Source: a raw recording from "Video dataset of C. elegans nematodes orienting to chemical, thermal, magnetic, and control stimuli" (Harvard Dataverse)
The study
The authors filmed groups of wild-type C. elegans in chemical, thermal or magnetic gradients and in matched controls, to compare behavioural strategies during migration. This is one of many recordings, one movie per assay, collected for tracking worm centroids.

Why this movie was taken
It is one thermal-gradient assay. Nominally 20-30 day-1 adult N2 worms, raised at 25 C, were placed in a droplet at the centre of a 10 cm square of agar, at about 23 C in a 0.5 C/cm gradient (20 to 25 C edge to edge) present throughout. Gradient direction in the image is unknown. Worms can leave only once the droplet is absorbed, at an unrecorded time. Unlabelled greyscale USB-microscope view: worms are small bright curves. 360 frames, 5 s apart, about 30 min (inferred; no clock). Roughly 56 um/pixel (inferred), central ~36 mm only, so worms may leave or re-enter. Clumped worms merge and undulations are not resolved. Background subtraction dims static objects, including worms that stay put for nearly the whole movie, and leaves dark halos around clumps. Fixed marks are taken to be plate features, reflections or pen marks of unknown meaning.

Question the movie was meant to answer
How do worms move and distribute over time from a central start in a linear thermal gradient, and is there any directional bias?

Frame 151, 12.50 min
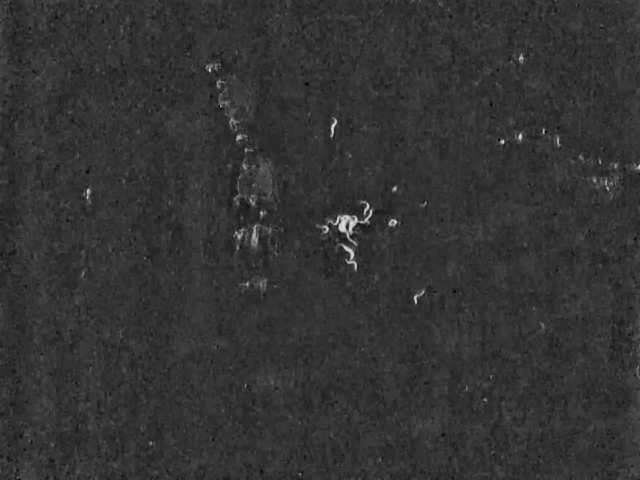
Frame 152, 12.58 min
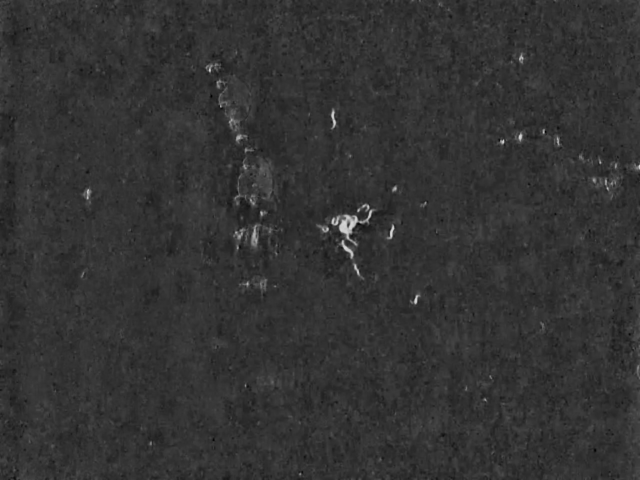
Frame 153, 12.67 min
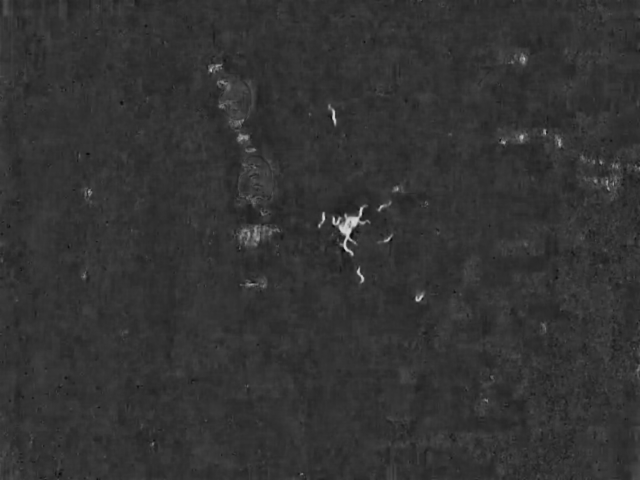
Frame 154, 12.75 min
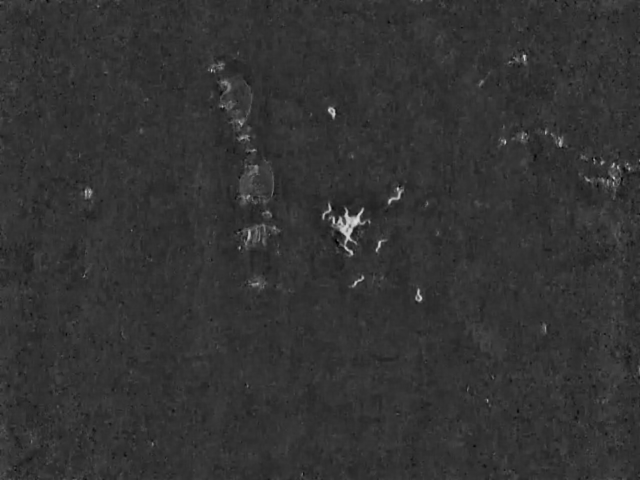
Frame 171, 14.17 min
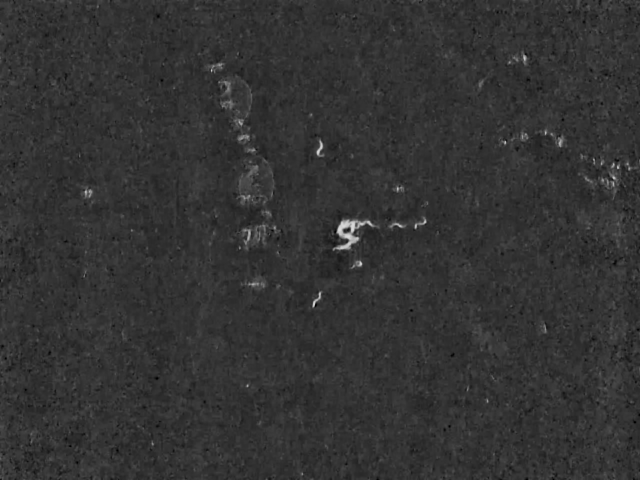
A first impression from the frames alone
A lasting change in the fixed marks near 12.6-12.75 min coincides with coiling of two well-separated worms, suggesting an unrecorded disturbance. Seen in frames: up to frame 152 the fixed marks look constant. From frames 153-154 the left column is redrawn as an outlined oval. By frame 165 single spots have become doublets, and the spot nearest the clump sits slightly to one side of its earlier place. These changes last to the end, so a momentary compression fault does not explain them. In the same 10 s the original free worm (about 7 mm above the clump) closes into a ring, and the escapee on the opposite side (about 5 mm out) folds tightly. Several worms also break away around then. Established: C. elegans responds to a plate tap with touch-neuron-driven reversals, which can end in omega turns. Inference: the plate or camera was bumped, or the optics or lighting changed. If the plate was bumped, some turning and release here is mechanosensory, a confound the notes do not consider. Loosening had already begun by about 11 min, so a bump could only have added to it.

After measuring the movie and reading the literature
Small picture jump; worm response not shown
About 12.6 minutes in, the fixed picture features of one recording shift sideways by roughly half a pixel and stay shifted, but whether the worms felt anything is not shown: one of the two curled worms was already bending, and free worms curled no more than before in the first ten seconds, although they curled somewhat more over the following minute.

What is not shown comes first: no sensor recorded a bump, reversals shorter than five seconds cannot be seen, and the population coil test is mixed.

The worms begin as a clump and trickle out. The first reader noticed that fixed marks change for good near 12.6 min, just as two free worms curl up, and suspected a disturbance.

The image change is real. The left column of marks loses its match to its earlier appearance between frames 152 and 154 and never regains it. It passes through a blurred frame that is not a codec refresh. With the dimmed background added back, 460 marks shift rightward by a median 0.58 px; four fake steps give at most 0.07. The amount depends on the background model and varies between marks, so a change of light or tilt is as possible as a slide. The 'redrawn oval' is mostly processing: restored images show the same ovals before and after.

The worm half is weak but not dead. Of the two named worms, one is bent in frame 152, before most of the step; the other does close into a ring in 154, but it curls strongly in 12 bouts over 213 frames, about every 90 s. Across free worms, curled fractions in the ten seconds before and after are 4/12 and 3/14. Over a minute they rise, from 7/74 to 16/75 with one object filter (matched at 12% of other times) and from 7/79 to 27/94 with a looser one (matched at 3%). Area-normalised shape gives 15-20%. I read this as an unusually quiet minute followed by a return towards the usual level, but that is inference. Movement in the clump was climbing more than a minute earlier.

In a scan of 43 windows per movie, 1 of 5 other movies, a no-stimulus control, shows a comparable shift, 0.35 px near frame 21; four show none. Bent objects there did not jump (16/38 before, 19/40 after). Small movements of the set-up are therefore not specific to heat.

The dataset record mentions no disturbance; the preprint was not reachable. Tap-evoked reversals (PMC6054533) and spontaneous coils on bare agar (PMC5030097) are both described. What remains is a quality note.

I judge this a sub-pixel imaging disturbance, about 90% likely, with turning that needs no mechanical cause, about 75%. A shift under a pixel should hardly alter centroid tracks (inference), though background subtraction is better done separately on each side of frame 153.

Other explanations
1. Plate bump that worms felt: about 15%. For: upper worm's ring at 154; 12-frame coil rise (7/79 to 27/94). Against: escapee bent first; 2-frame coils 4/12 before, 3/14 after; sharp heading changes 22% of 9 at frames 153-158 against 33% of 30 before. A reversal lasting under 5 s would be missed, so it is not excluded.
2. Lighting or reflection change with no displacement: about 25% of the imaging explanation. For: marks move unequally. Against: texture also appears to shift right about 0.3 px at low contrast.
3. Codec or background processing alone: under 5% for the step, since 153 is not a refresh frame and the change lasts; likely for the 'redrawn' look.
4. The step accelerated release from the clump: under 10%. Motion rose about 75 s before, though it stayed high afterwards.
5. Coil rise from clump loosening and more fragmented objects as worms spread: plausible, not separated.

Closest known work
Nearest: PMC6054533 (passages opened): plate taps evoke reversals in young adults, rarely forward acceleration, and animals in mid-turn ignore stimuli. Same: proposed mechanism. Differs: delivered, timed stimuli; here none is recorded. PMC5030097 (passages opened): omega and delta coils occur spontaneously on featureless agar, with an early delta-turn bias attributed to mechanical perturbation of picking. Same: spontaneous coils and a handling confound. Differs: high-resolution single worms. PMC10105302 (passages opened): plate wrapping changes tap responses and spontaneous reversals. Same: plate handling as confound. Differs: not an incidental bump. Left as new: only a quality note that this recording has a sub-pixel step.

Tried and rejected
Registration on raw output (ghost-biased); autocorrelation of the difference (no clean peak); affine fits (no clear rotation). First coil count 9/79 to 23/75 used different static masks before and after; with one mask and 40-100 px it was 7/74 to 16/75, but with 30-100 px it is 7/79 to 27/94 or higher, so the size limit decides how strong it looks. Median speed was higher at 159-170 (7.4 against 3.8 px per frame) but not at 153-158 (3.3); I read this as too late for a brief tap response, but a lasting arousal is not excluded. First multi-movie script printed nothing, rerun in a check.

